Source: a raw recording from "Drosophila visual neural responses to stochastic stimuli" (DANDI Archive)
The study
The authors alter ion channel expression in single cell types of the fly motion-detection circuit and ask how the timing of excitatory and inhibitory inputs relates to the speed tuning of the direction-selective cells T4 (light edges) and T5 (dark edges). Mi1 is an excitatory input to T4.

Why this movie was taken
It is one of many recordings comparing manipulated flies with genetic controls; it was not chosen for what it shows and may be uneventful. A living female Drosophila overexpresses the potassium channel slowpoke in Mi1. T4 and T5 in the optic lobe carry GCaMP6f (brighter when calcium rises). Left panel: fluorescence, fixed contrast. Right panel: dF/F against each pixel's 25th percentile in the clip, from -40.7% (black) to +456.0% (white). The session included sine-wave gratings, but what was shown during this clip, and when, is not stored. The clip covers 0 to 59.69 s, the first 780 of 12762 raw frames, averaged in fours (about 0.31 s per frame, assuming 13 Hz; the series header says 3 Hz). Frames seem already motion-corrected, so black margins, edge artefacts and jumps are possible; horizontal stripes or uniform flicker are probably stray stimulus light. Scale and orientation are not recorded.

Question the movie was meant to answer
How do T4 and T5 calcium signals behave during visual stimulation when slowpoke is overexpressed in Mi1?

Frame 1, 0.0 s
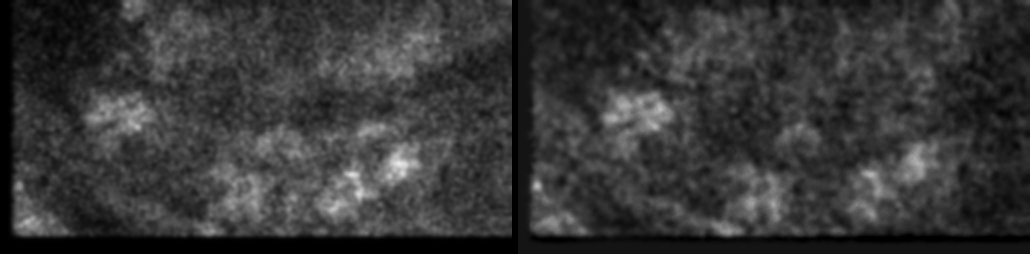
T4 and T5 are the fly's first direction-selective neurons. From other work, T4 compares excitatory and inhibitory inputs with different timing from neighbouring points in the eye, Mi1 and Tm3 being the main excitatory drive, and reports moving light edges. T5 does the same for dark edges through a separate set of inputs. Four subtypes of each send axons to four lobula plate layers, one per motion direction. Slowpoke is a calcium- and voltage-gated potassium channel. Extra copies in Mi1 should speed its repolarisation and probably make its signal briefer, which could change the speeds T4 prefers. T5, which does not rely on Mi1, offers a partial internal comparison, although GCaMP6f labels both types here.

At the start, some T4/T5 processes already hold raised calcium. Several compact clusters, separated by dimmer neuropil, are bright in fluorescence and also stand above their own 25th percentile in dF/F, so they are not bright simply because they contain more indicator. By contrast, the broad upper band is fairly bright in fluorescence but only weakly raised in dF/F, closer to its resting level. The clusters are probably groups of axon terminals serving neighbouring visual columns. Whether a grating or spontaneous activity drives them cannot be told from one frame.

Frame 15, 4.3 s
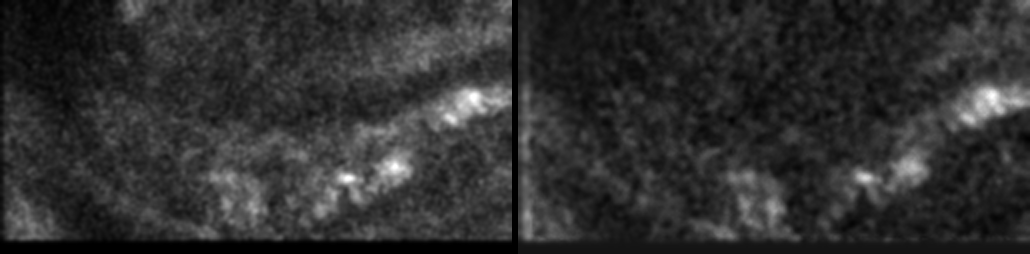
T4/T5 activity passes from one group of processes to another rather than rising across the whole population. The isolated cluster that was active at the start loses its calcium signal within about 2 s. Meanwhile, a compact group in the lower strip peaks near 0.6 s and stays raised for about 3 s. GCaMP6f usually decays within about a second, so that plateau probably needs continuing or repeated input, not one brief burst.

From about 1.5 s, neighbouring processes farther along the strip join in. Between 3.7 and 4.3 s, a segment farther still brightens sharply as the stretch next to it dims. The tissue shifts slightly, but nearby clusters keep their relative positions, so sideways movement alone does not explain this; a small focus change could contribute.

The strip is probably terminals within one lobula plate layer, where neighbours view neighbouring parts of the eye. A stimulus reaching new columns could produce this sequence, as could spontaneous activity. It cannot yet be tied to slowpoke.

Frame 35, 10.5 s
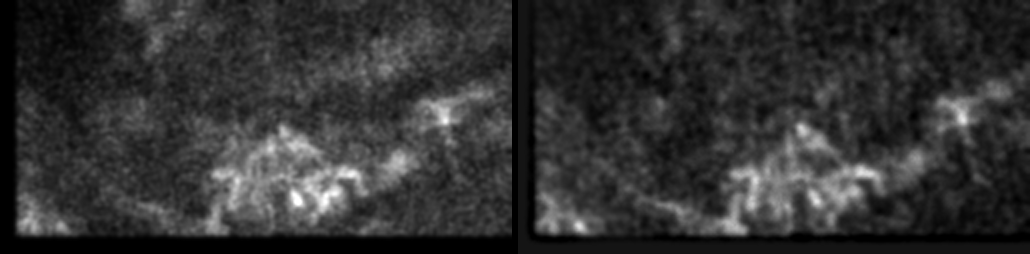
T4/T5 activity now switches from one persistent group to a broad, nearly simultaneous recruitment of its neighbours. The far segment of the strip holds its calcium signal for about 5 s, then weakens and narrows by 10.5 s. The middle clusters fade almost to rest by 8.3 s. A small group relights by 9.5 s, and over the next second signal rises steadily around it and back along the strip toward the far segment. By 10.5 s a branched network is bright there, showing fine neurites that were indistinct before.

Such joint onset probably reflects shared input to many neighbouring cells. The drive is likely visual: other flies in the same dataset, including a genetic control, also become more active at about this time after their recordings begin. The upper band does not rise with the network, so this is not a uniform flash of stray light. The tissue shifts only slightly and the dark cleft between layers keeps its place, so a change of focal plane can explain little of a rise that builds over a second.

The active area extends beyond the original strip, which weakens my earlier single-layer reading. A response that control flies share cannot be assigned to slowpoke.

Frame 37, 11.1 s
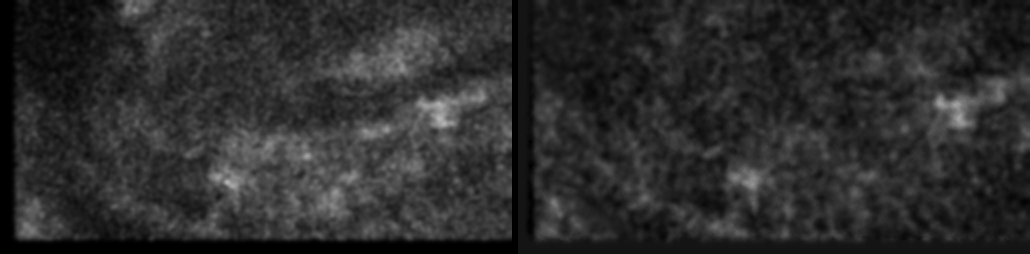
The T4/T5 network that appeared by 10.5 s is gone within about 0.6 s. Most of the loss comes in the first 0.3 s, when the fine neurites blur and dim together. By 11.1 s only a small group at one edge of the network remains clearly raised, while the far segment of the strip stays active throughout. The simplest reading is that the shared drive ended abruptly and the cells cleared calcium about as fast as GCaMP6f can report.

The far segment loses its thin side process, so a little focus drift may add to the blurring. However, the dark cleft and the resting upper band stay where they were, and the far segment barely changes in strength, which argues against the focal plane having left these terminals. The two groups therefore follow different input: the network briefly shared a drive, while the far segment keeps its own lasting one. At three frames a second, this decay is too coarsely sampled to be read as a slowpoke effect on timing.

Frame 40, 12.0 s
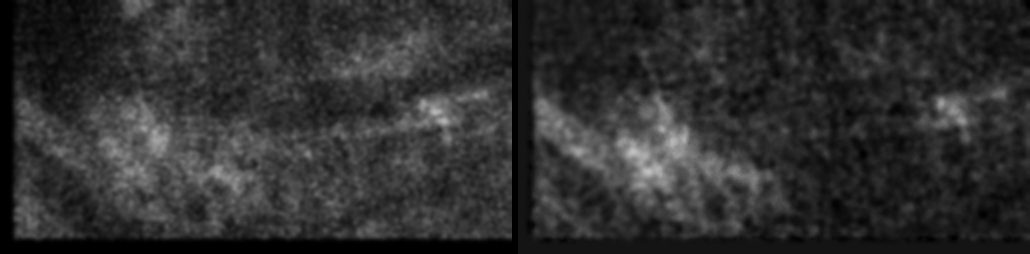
T4/T5 activity now starts at the near end of the strip, well away from the persistent far segment. A faint outline at 11.4 s becomes a bright mesh around dark gaps at 11.7 s, at the place of the cluster that was active at 0 s. By 12.0 s signal has spread from it toward the middle of the strip and into a separate oblique band at the near edge of the field. Drive is therefore passing from one set of columns to the next, as it would if an edge moved across the eye, because the lobula plate is retinotopic (PMC5582866). Other flies in the dataset, including a genetic control, show activity leaving the same end at 11 to 12 s, which makes a visual stimulus the likely cause.

The oblique band probably carries T4/T5 axons or their dendrites in a neighbouring neuropil, and the dark gaps are probably unlabelled profiles. The far segment keeps its signal and form, and the cleft keeps its place, so neither a focus shift nor a field-wide flash explains the spread. As control flies share it, the spread is not a sign of slowpoke.

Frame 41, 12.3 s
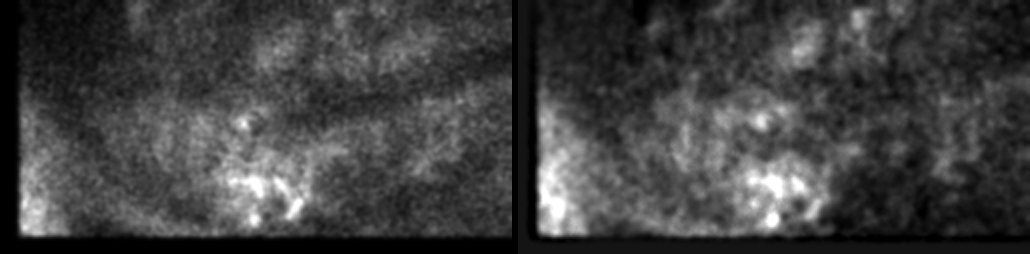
The front of T4/T5 activity has moved from the near end into the middle of the strip. Within 0.3 s the mesh and oblique band lose their form as intensely bright spots and a short rod-like neurite appear around dark gaps in the middle columns, which were nearly silent before. Terminals in the upper band brighten at a similar position, and one edge of the field glows broadly. Such ordered recruitment fits a moving edge driving successive columns, seen at once in more than one layer.

The edge glow probably comes from another neuropil that also holds T4/T5 processes, perhaps T4 dendrites in the deepest medulla layer. In a control fly whose view takes in more of this side, a curved band lights during its own sweep, with thin axon-like processes running from it.

The tissue does shift slightly, and the far segment loses its sharp outline, so some redrawing of fine structure is movement. But the cleft keeps its place while the active region travels much farther than the tissue does. Calcium entering new columns is the better explanation, though the shift makes the size of individual responses unreliable.

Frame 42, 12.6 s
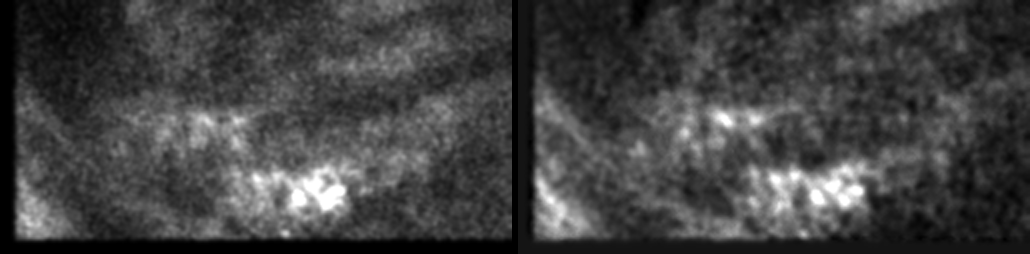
The T4/T5 response keeps advancing along the strip. Within 0.3 s the rod-like neurite and most of the intense spots seen at 12.3 s lose their form, and a tight group of rounded, bouton-like profiles stands out just beyond them, toward the far end, bright in both fluorescence and dF/F. As the active group is always the next one along, newly driven columns explain the change better than a chance new section through the tissue.

The rounded profiles are probably clustered axon terminals with high calcium. A second group nearer the cleft is also bright, so terminals at more than one depth answer together. That could reflect T4/T5 axons ending in different lobula plate layers, or T4 and T5 terminals within one. The broad glow at the field's edge shrinks to a wedge beside a thin oblique band, probably axons, as that neuropil's response passes.

The upper band also changes texture, so slight movement is still mixed in, but the cleft and layers remain recognisable. The advance shows that this circuit still responds in retinotopic order with slowpoke raised in Mi1; it does not show whether the timing is altered.

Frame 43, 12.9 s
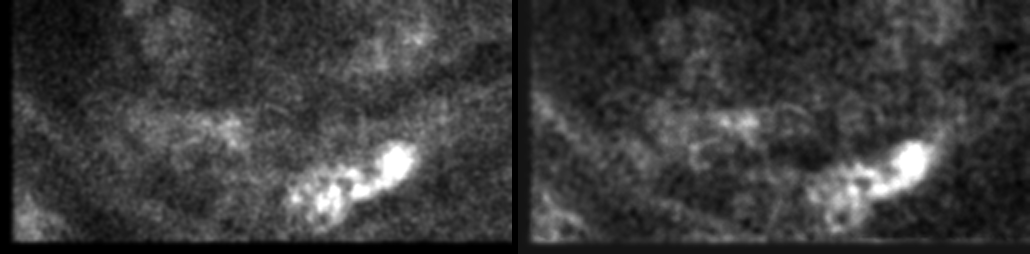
The T4/T5 response now reaches the far part of the lower strip. Within 0.3 s the separate bouton-like profiles of 12.6 s give way to a dimmer mesh around small dark gaps, and a continuous bright process runs from it to a large, compact swelling in columns that were only weakly active before. The front has crossed most of the strip in about a second, each group dimming as the next one lights. That order, rather than a reshuffling of the whole field, is what a single edge passing over neighbouring columns should produce.

The swelling lies at the site of the compact group that stayed raised from 0.6 to about 3.6 s, below the far segment seen until 12.0 s. The same terminals are probably being driven again, perhaps by an edge reaching their part of the eye. The middle group nearer the cleft remains raised behind the front, so not every terminal follows the front equally quickly.

The upper band changes texture again, so slight movement cannot be excluded. The swelling's signal reaches the display limit, so its true peak is unknown.

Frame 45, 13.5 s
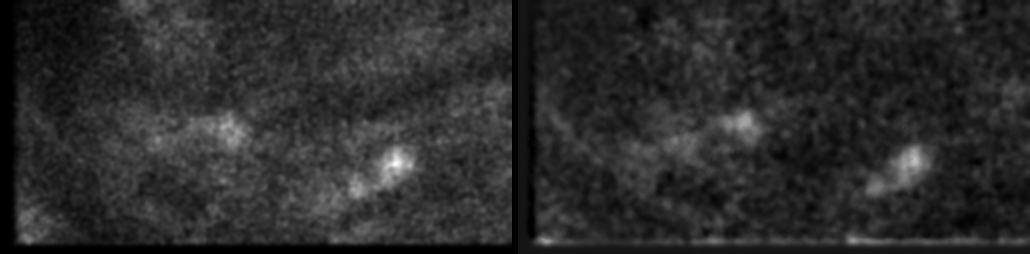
The T4/T5 terminals in the swelling are losing calcium, probably because the moving drive has passed beyond their columns. The mesh beside the swelling goes first, mostly within 0.3 s, as expected if the front left it earlier, while the swelling's core still reaches the display limit at 13.2 s. By 13.5 s the core has also dimmed, leaving a rounded profile and a smaller lobe at its base. Mean dF/F over the group falls by more than half in about 0.6 s, which is plausible for GCaMP6f clearing after input stops.

The swelling keeps its place throughout, and the middle group stays raised, so the dimming is not field-wide. The front does not continue into the region of the far segment, whose signal has also ended. That may mean its terminals belong to a layer with another preferred direction, or that the plane runs out of the driven layer there.

Patches in the weakly active upper band fade too, so a little focus drift may contribute. Because the peak is clipped, the decay rate cannot be measured exactly or compared with controls for a slowpoke effect.

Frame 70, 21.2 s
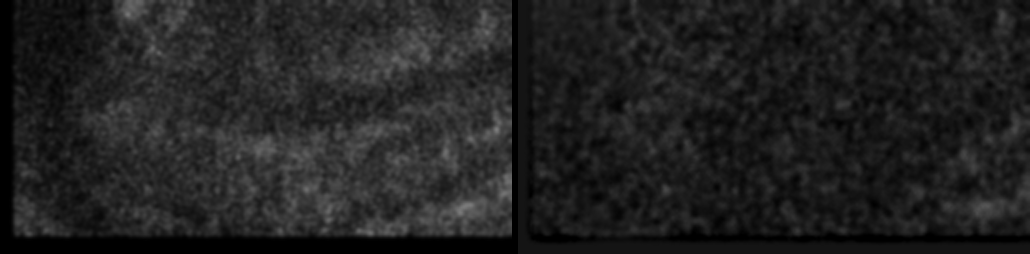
T4/T5 activity subsides to near rest, but not without interruption: one group of terminals refires before the quiet is reached. By 14.8 s the large swelling has given way to a few small points, having already dimmed strongly before the tissue shifted sideways from 14.5 to 15.1 s. The middle group is down to a diffuse signal by 16.0 s. At 16.3 s terminals beside its place, toward the near end, brighten more than threefold within 0.3 s, then fade over about a second. They stay weakly raised until a second burst at 19.1 s, with processes extending below it, which is gone by 19.7 s. Two onsets in one place point to repeated local drive.

Two smaller exceptions appear: a point-like process beside the cleft near 18.8 s, and an oblique band at the field's far edge from about 19.4 s, already weaker by 21.2 s. After 20 s the layered neuropil and its cleft keep the same form close to their own baseline, so the visible bands are mostly resting indicator.

The quiet could mean that no stimulus was driving these columns, or that the fly became less active; in other work, behavioural state changes visual gain. None of this isolates slowpoke's effect.

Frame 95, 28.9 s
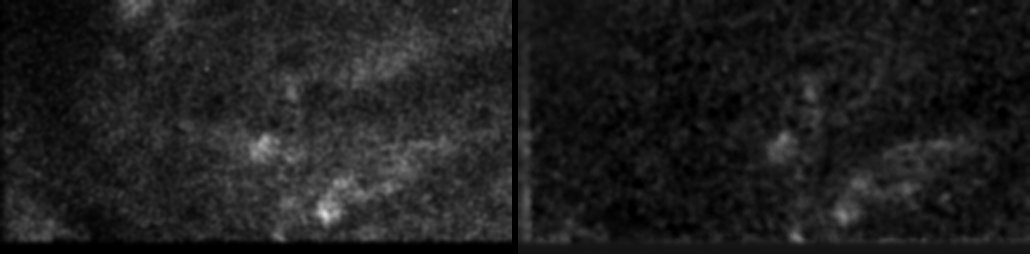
T4/T5 processes leave the quiet state in two localised bouts of activity. A fine neurite beside the cleft brightens weakly at 22.5 s, and a lower cluster climbs from 22.8 s to its highest at 23.7 s, with a point near the cleft. The distant cluster at the near end, where terminals were active at 0 s, then dominates: it more than doubles between 23.7 and 24.0 s and has lost most of its signal by 24.9 s, leaving a dim mesh. Little remains at 26.5 s. The lower cluster begins to return at 27.4 s. At 28.6 s it peaks again with the cleft-side point, a middle cluster and an oblique band, all still visible at 28.9 s.

The upper band and cleft stay largely recognisable, so calcium explains these changes well, and the recurrence shows that responsive terminals remained in plane during the quiet.

Four other flies, including a genetic control and two with the same Mi1 manipulation, show activity sweeping along the lobula plate between 23 and 26 s. Here that stimulus probably also drives the first bout, but no group-to-group sweep is seen. As another fly with extra slowpoke does sweep, this difference may lie in the plane, the part of the eye sampled or the fly, and is not a slowpoke effect.

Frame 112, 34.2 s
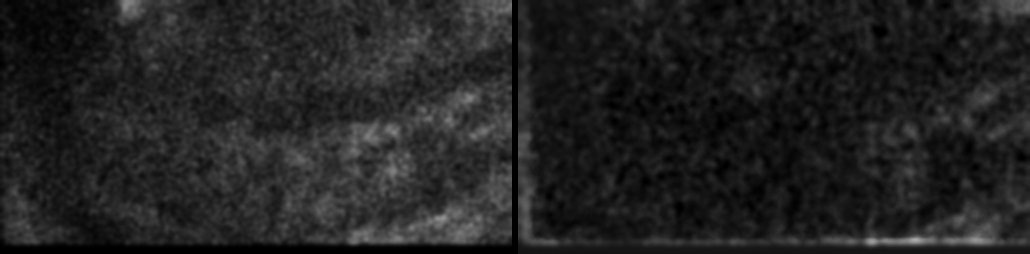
T4/T5 activity returns to the same lower cluster in a series of short, weakening bursts. By 29.8 s the cleft-side point and middle cluster have lost their signal, while a small branched group farther along the strip is raised. At 30.2 s the lower cluster fires again, to about its 28.6 s strength, together with a branched group along the cleft toward the near end. Little remains at 30.8 s. The lower cluster rises again at 31.7 s, with a process along the cleft, and faintly at 32.9 s. Its peaks are about 1.2 to 1.5 s apart, so the same local terminals are receiving repeated input, from a stimulus or a spontaneous rhythm. GCaMP6f has time to decay between peaks.

By 34.2 s a different, broader set of processes in the far part of the strip is modestly raised, around a darker patch. An oblique band at the field's edge had already appeared by 33.2 s, though it borders a motion-correction artefact. The layers and cleft stay in place, so the new rise is probably calcium entering far-end columns. Several other flies, including a control, also become active at their far end at 33 to 34 s, which suggests a visual stimulus.

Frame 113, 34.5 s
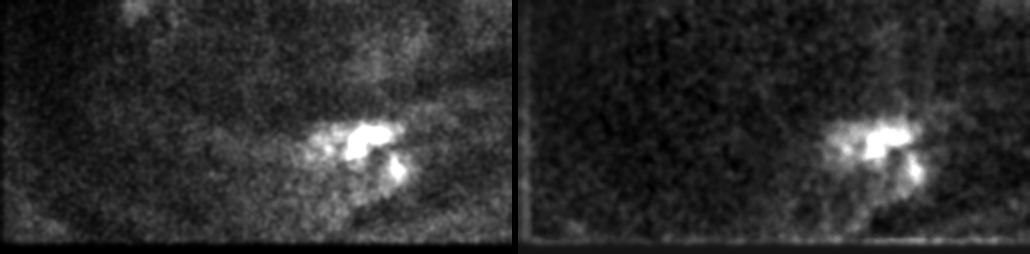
A compact group of T4/T5 processes in the far part of the strip takes in a large calcium load within 0.3 s. Its core passes the display limit in both fluorescence and dF/F, forming an arch with a separate spot beside a dark gap and a dimmer mesh alongside. The two brightest parts lie close to patches already visible at 34.2 s, so the modest rise then was probably the start of this response.

The drive looks local: most surrounding neuropil stays near baseline, ruling out a field-wide flash. Neighbouring terminals sharing input from a few visual columns would respond this way when an edge crosses those columns. Processes farther along, toward the far end, were raised at 34.2 s and fade as the arch lights, so the drive may be moving inward along the strip.

The layers and the cleft between them keep their places, so a new section through the tissue is an unlikely cause. The arch lies nearer the cleft than most of the terminals in the 12.3 to 12.9 s sweep, which may mean that a different lobula plate layer is responding. With the peak clipped, neither response size nor a slowpoke effect can be judged.

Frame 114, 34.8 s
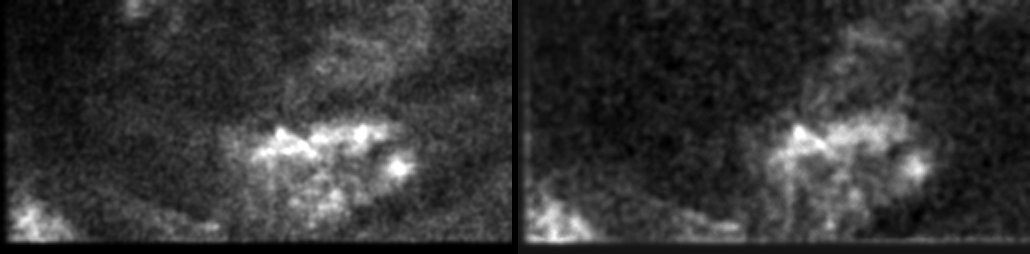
T4/T5 activity is travelling along the strip toward the near end. Within 0.3 s the arch falls below the display limit in most places, while a tent-shaped pair of processes lights up on its middle-group side and fine mesh appears below. The separate spot beside the dark gap stays in place, only slightly dimmer, so earlier-driven terminals remain in the plane holding calcium as the next columns are recruited. The direction is opposite to the sweep at 12.0 to 12.9 s, as expected if an edge now crosses the eye the other way and drives a subtype with the opposite preference. From other work, such subtypes end in adjacent lobula plate layers (PMC5582866).

The upper band brightens above the same columns, with fine curved outlines, so a second layer or neuropil answers together with the strip. A cluster and an oblique process also light at the near corner of the field. These are probably T4 dendrites in the medulla and axons leaving it: in a control fly, a curved band and thin processes there respond during its own sweep.

Brain movement is slight and would not produce this order. The response is shared with control flies, so it is not evidence for a slowpoke effect.

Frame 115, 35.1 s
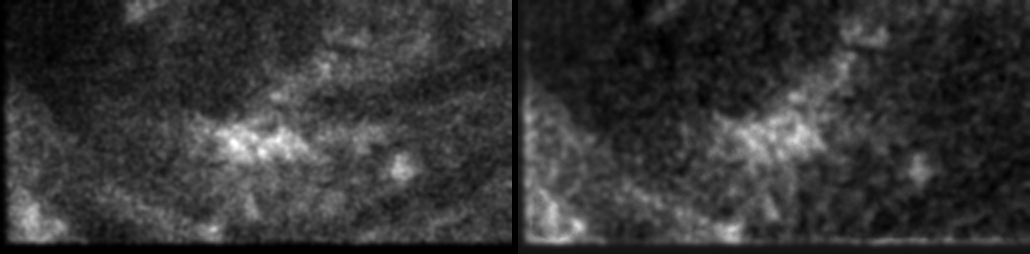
The T4/T5 response front has moved on to the middle of the strip. Within 0.3 s the sharp tent-shaped pair gives way to a blotchy, less intense patch reaching toward the near end, while the remains of the arch and the fine mesh below mostly fade. Columns that responded first are clearing calcium as the next ones are driven. The separate spot beside the dark gap shows this best: it keeps its place and loses more than half of its dF/F in this step.

The upper band moves in step. Its curved outlines are replaced by an oblique process running up from the patch, which suggests that matching columns in a second layer are joining. The glow at the near edge of the field grows and spreads along that edge, as it might if T4 dendrites in a neighbouring medulla layer follow the same edge in their own map; thin oblique processes beside it are probably axons.

The texture of the upper band is redrawn, so slight movement may add to the change, but the cleft keeps its place. Moving visual drive now explains the ordered change better than a shift of plane. Nothing here is specific to slowpoke.

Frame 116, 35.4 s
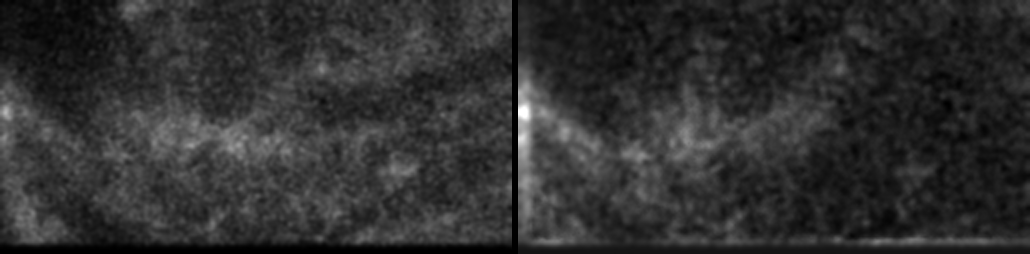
The T4/T5 front reaches the near part of the strip, and the response weakens as it goes. Within 0.3 s the patch's sharp core and the fine branches below give way to a softer band lying closer to the near end. The strongest activity has crossed most of the strip since 34.5 s, in about 0.9 s. A front that keeps moving the same way for four successive frames is good evidence that drive is passing between columns, and other flies, including a control, show the same direction of travel at this time.

The oblique process in the upper band almost vanishes too. The broad glow at the near edge narrows to an oblique streak, probably axons or dendrites in the neighbouring neuropil, with an intense spot at the border, where motion correction is unreliable.

The separate spot beside the dark gap still holds its place in fluorescence but has fallen to a small part of its peak in dF/F, about 0.9 s after it lit. That is a plausible time for calcium to clear after a brief drive. Frames are too far apart, and the first peak is clipped, to use it as a measure of slowpoke's effect.

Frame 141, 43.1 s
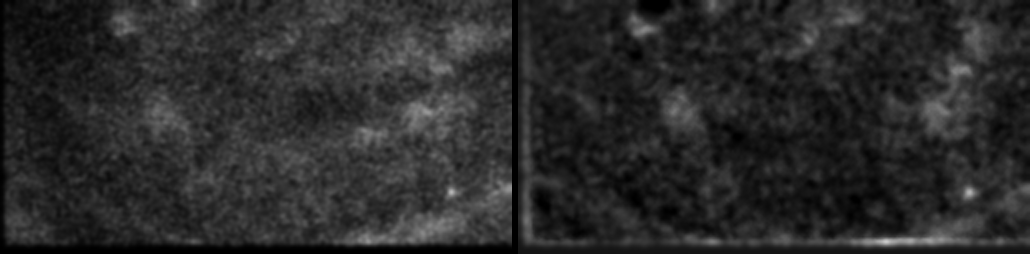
T4/T5 activity completes its sweep, returns to near rest, then rises again in other groups. At 35.7 s the raised processes lie at the near end of the strip and in the upper band above it, the last columns in the line, and they are gone by 36.3 s. Only faint middle processes remain to 37.8 s. From 38.5 s far-end and middle processes rise together, a diffuse signal fills the upper band by 40.0 s, and by 40.6 s a ring of processes stands out around a dark centre toward the near end. The balance of activity moves nearward over about 2 s, more slowly and far less sharply than the sweep before it. Slight movement may contribute, but slow recruitment of further columns is a fair reading.

From 41.5 s a compact cluster beside the ring's former place is the strongest group. It peaks near 42.2 s and then dims without moving, while a distant cluster along the cleft stays raised. Their separate time courses suggest separate local drive, visual or spontaneous. At 43.1 s the tissue is displaced: a resting bright spot at the upper border shifts, leaving a dark dF/F hole. None of this isolates slowpoke's effect.

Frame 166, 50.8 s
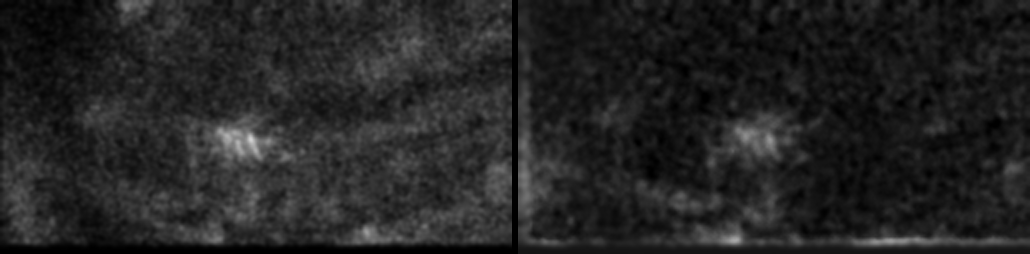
T4/T5 activity ends in one part of the strip, falls to near rest, then resumes in other terminals. The distant cluster along the cleft is still raised at 44.3 s. By 45.5 s it is a weaker branched group, while a point-like process beyond it, toward the upper band, brightens strongly from 45.2 s. Both are near baseline at 46.8 s, with the layers still recognisable, so calcium clearance is a likely cause. In four other flies, including a genetic control and two with extra slowpoke in Mi1, activity sweeps along the lobula plate between 45 and 48 s. No such sweep is seen here, so this plane or this part of the eye probably misses most of that response.

By 48.3 s two separate compact clusters are raised. The one at the near end is gone by 49.2 s, but the central one remains at about the same place through 50.8 s. That outlasts GCaMP6f decay after one brief burst, so continuing or repeated local input is probable. Processes along the cleft toward the far end join briefly, clearest near 49 s.

The central cluster's parallel streaks keep their place and form from 50.5 to 50.8 s, so they are probably fine neurites or rows of boutons.

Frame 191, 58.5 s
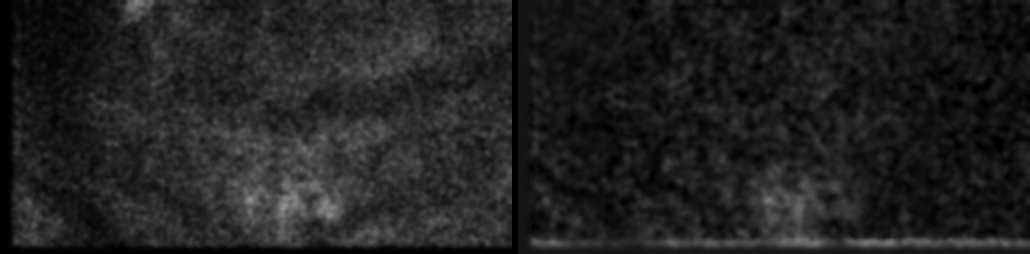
T4/T5 terminals continue to take turns, with local activity separated by near-complete rest. The central cluster keeps its parallel streaks until 51.4 s, while terminals at the near end are weakly raised. It then loses signal, and from 51.7 to 52.6 s small processes beside and below it, toward the far end, brighten. Nearly all are gone by 53.2 s. Streaks that last about a second in one place are probably real neurites or rows of boutons, blurred when signal and focus soften.

Another group, nearer the ring's former place, appears by 54.2 s and strengthens in place to 56.0 s, when distant spots along the upper band join it. It falls within about 0.9 s and all are near baseline by 57.2 s. A rise sustained for about 2 s suggests continuing or repeated input; ending drive and calcium clearance explain its loss, because the layers stay recognisable.

A broad, mottled patch rises at 58.5 s in the lower strip. The tissue has drifted by then, as a wider blank margin shows, so displacement may contribute. But other flies, including a control, also become active at this time, so a visual stimulus is the likelier cause. A rise shared with controls reveals no slowpoke effect.

